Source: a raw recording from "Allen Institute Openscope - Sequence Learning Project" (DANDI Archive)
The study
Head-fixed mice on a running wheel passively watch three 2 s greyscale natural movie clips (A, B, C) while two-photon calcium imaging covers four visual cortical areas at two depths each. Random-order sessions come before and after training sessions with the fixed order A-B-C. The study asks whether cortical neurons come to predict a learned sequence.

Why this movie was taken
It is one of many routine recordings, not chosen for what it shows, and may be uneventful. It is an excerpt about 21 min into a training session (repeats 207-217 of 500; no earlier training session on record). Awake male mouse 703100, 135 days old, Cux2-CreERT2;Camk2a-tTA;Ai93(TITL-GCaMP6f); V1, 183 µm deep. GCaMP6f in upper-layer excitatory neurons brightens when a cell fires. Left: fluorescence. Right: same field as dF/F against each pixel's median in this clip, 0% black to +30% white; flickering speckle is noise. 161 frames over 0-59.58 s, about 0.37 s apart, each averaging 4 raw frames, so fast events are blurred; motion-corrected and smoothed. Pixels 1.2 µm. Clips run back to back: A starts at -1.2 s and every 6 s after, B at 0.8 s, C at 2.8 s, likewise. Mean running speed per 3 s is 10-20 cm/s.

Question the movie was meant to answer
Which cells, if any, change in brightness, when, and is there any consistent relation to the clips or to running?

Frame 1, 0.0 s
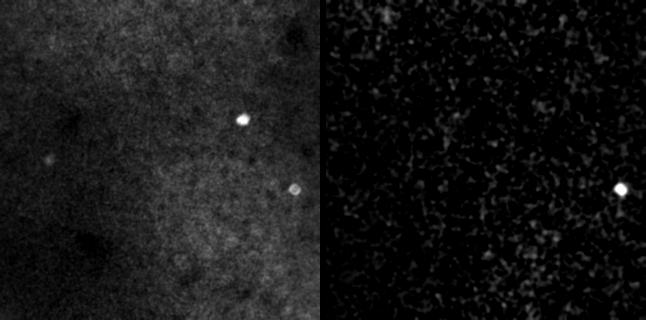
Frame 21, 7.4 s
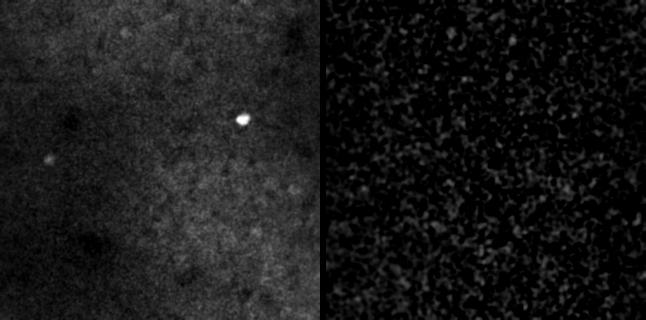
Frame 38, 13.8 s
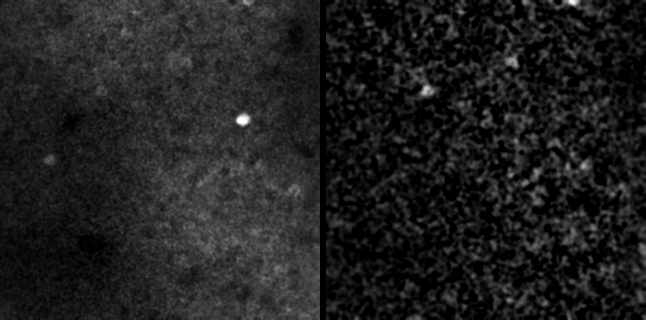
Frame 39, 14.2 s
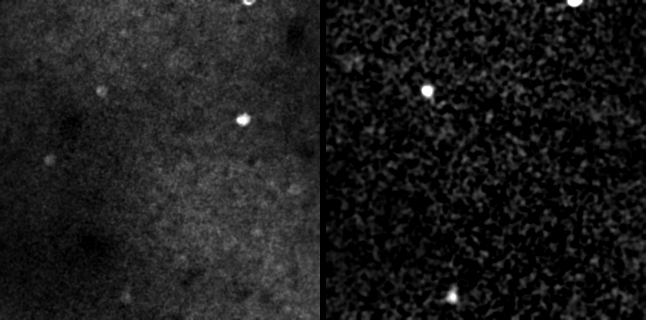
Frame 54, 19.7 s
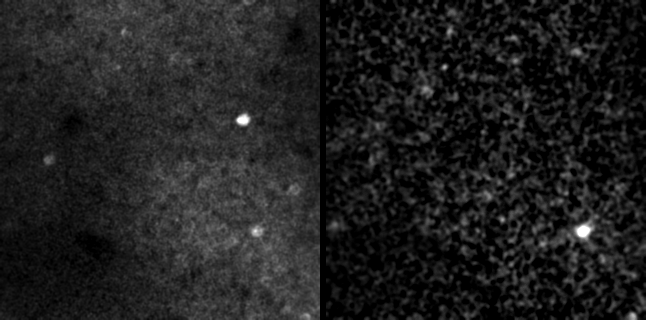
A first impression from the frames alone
The last two or three cycles recruit cells seen in the first cycles but missing from the middle of the minute. Several clip-locked events appear at both ends of the excerpt but were not noted in between. The left-of-centre cell fires early in C at 3.4 s and again at 51.4-52.5 and 57.7 s. The border soma fires in mid-C only at 3.7-4.5 and 57.7-58.5 s. One upper-left cell fires about 1 s into B at 1.5-1.9 and 55.9 s. The ring cell of the first frame fires late in A at 0.0 s, then only at 42.1 s and 54.0-55.1 s. The triangular cell fires at 12.3 s and 54.4 s. The upper-right A-onset cell does the opposite: it is active from 17.1 to 46.9 s and silent when A starts at 52.8 s. Trial variability may therefore be organised, with the network leaving and re-entering a slow state that sets which cells the same clip recruits. This is inference from sparse events. Slow axial drift that returns, or picking matches after the fact, could give the same pattern.

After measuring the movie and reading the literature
V1 cells respond alike early and late
In one minute of repeated movie clips, the early and late repeats drew on somewhat more similar sets of mouse visual cortex cells than the middle repeats did (72 of 98 cell spots leaned the same way at both ends, about 59 expected by chance), but no other movie repeated this robustly and nothing shows that the brain re-entered a particular state.

A mouse saw the same six-second A-B-C sequence about ten times. The first reader noticed cells that fired near the start and end but not between, and proposed that the network leaves a slow state and returns.

The decisive tests, recurrence over hundreds of cycles and regression on pupil, gaze and focus, cannot be run on this minute. Replication came out against: none of five other movies repeats the pattern robustly. A second session from this mouse seemed to, but its effect vanishes when one cycle is dropped.

Of the six named cells, two hold as stated: the left-of-centre C cell and the upper-right A cell. The 'border soma' is two touching cells, and the one active in C at 4 and 58 s also fires during B in five cycles, three of them mid-minute. The upper-left B cell still peaks about 1 s into B when averaged from 6 to 54 s, so its gain falls; it is not absent. The triangular cell first fires in cycle 3, and the ring cell has weak mid-minute events.

The population pattern is nevertheless present in this movie. With common gain removed, early and late cycles are more alike than either is to the middle, by 0.193 against 0.001±0.029 for shuffles, and this survives without the named cells and in both halves of the field. A free search for the middle block gives p=0.002. Of 98 ROIs, 72 lean the same way at both ends, against 59.4 expected. It weakens to 0.133, p=0.016, when cycles are cut at clip A, and to 0.083, p=0.031, after adjusting for activity, running and sampling phase. The strict count of cells missing from the middle is borderline.

Frame averaging is unlikely to have made it: simulated sampling alias is near zero, although similarity does track sampling phase. Measured running does not explain it. Small focus changes remain open, because anatomical similarity follows activity similarity.

What is seen is shared, graded variability. What is not seen is re-entry: the main component is dominated by cycle 4, and a memoryless random factor puts both ends on the same side of the middle in 60% of simulations. The cause is untested.

The nearest paper opened, PMC9481246, already shows that similarity between movie repeats in mouse V1 depends on behavioural state; PMC8397750 shows timed response episodes with variable gain. What remains new is one short example.

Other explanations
1. Common gain or activity level (about 10% as the whole cause). For: activity per cycle correlates -0.63 with the main similarity component; similarity depends on activity (Mantel p=0.006-0.015). Against: survives gain removal (0.193) and covariates (0.083, p=0.031).

2. Returning axial drift (about 12%). For: anatomical and activity similarity correlate across cycle pairs (r=0.41, p=0.006); quiet bright somata show a weak trend (0.044, p=0.068); in rec_16015650 dark spots give 0.059, p=0.007; placebo spots give 0.046 for z>2, p<0.003, though 0.017, p=0.22, for the full trace. Against: anatomical ends effect not significant (0.0175, p=0.165); per-cycle contrast does not follow an ends-vs-middle course; lateral shift within 0.1 px. Not excluded.

3. Frame-sampling alias (about 5%). A cycle is 16.11 frames, so cycle 10 returns to cycle 1's sampling phase. For: similarity vs phase difference r=-0.50, p about 0.005; also r=-0.50, p=0.007 in rec_16015700. Against: simulated alias 0.003±0.035; effect grows with 6 s bins.

4. Running (about 3%). r=0.05, p=0.60 in the main movie; r=-0.33, p=0.03 in rec_16015650.

5. Chance or matching after the fact (about 10%). For: 4 of 6 named cells need correction; no robust replication; test chosen on the same minute. Against: search-corrected p=0.002, named cells removed 0.149.

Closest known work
Nearest opened: PMC9481246 (Sadeh & Clopath 2022; passages). Same: population-vector similarity over repeats of a natural movie in mouse V1 depends on behavioural state (pupil, running), also within blocks, rather than on elapsed time; a low-dimensional component tracks pupil. Differs: Neuropixels, 30 s movies, minutes to hours, pupil measured. Left as new: only a one-minute, 6 s cycle example in one calcium movie; no new principle.

PMC8397750 (Xia et al. 2021; opened at passages). Same: V1 two-photon responses to repeated movie clips are sparse episodes fixed in time with variable gain, differing between episodes of one cell; matches the upper-left cell and the right border soma. Differs: week-to-week focus.

PMC4534383 (The Nature of Shared Cortical Variability; abstract only). Same: common gain plus an offset affecting neurons to different degrees. Differs: no movie cycles.

PMC8397766 (abstract only). Same: movie responses drift. Differs: across sessions over weeks.

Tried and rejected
- Border soma as one C-only cell: rejected, two somata; the right one also fires in B.
- Upper-left B cell absent from the middle: rejected.
- My earlier reading that rec_16015650 repeats the effect: withdrawn, it rests on one cycle (0.116 to 0.001 without cycle 1) and the cell count is at chance.
- Brightness drift or bleaching: frame mean stays within about 2.5%, no trend; no repeated frames.
- Simple lag dependence: r=0.06, p=0.62.
- Few cells: jackknife minimum 0.180 of 0.193. Single cycle in the main movie: minimum 0.154.
- Projection, averaging, excerpting: each frame averages 4 raw frames and shifts sampling phase per cycle; simulated alias 0.003±0.035. The median baseline is one constant per pixel, so it does not depend on cycle. The 60 s excerpt sets which cycles count as 'ends', and moving the cut to clip-A onsets reduces the effect to 0.133, p=0.016.
- Lenient null: shuffling cells independently makes any shared co-activity look significant; order permutation and block search were relied on.
- Anatomical test sensitivity: imposed ±2% contrast gives 0.059 vs 0.0175 observed; smaller changes could be missed.
- Not possible: eye position, pupil, z, remaining repeats.

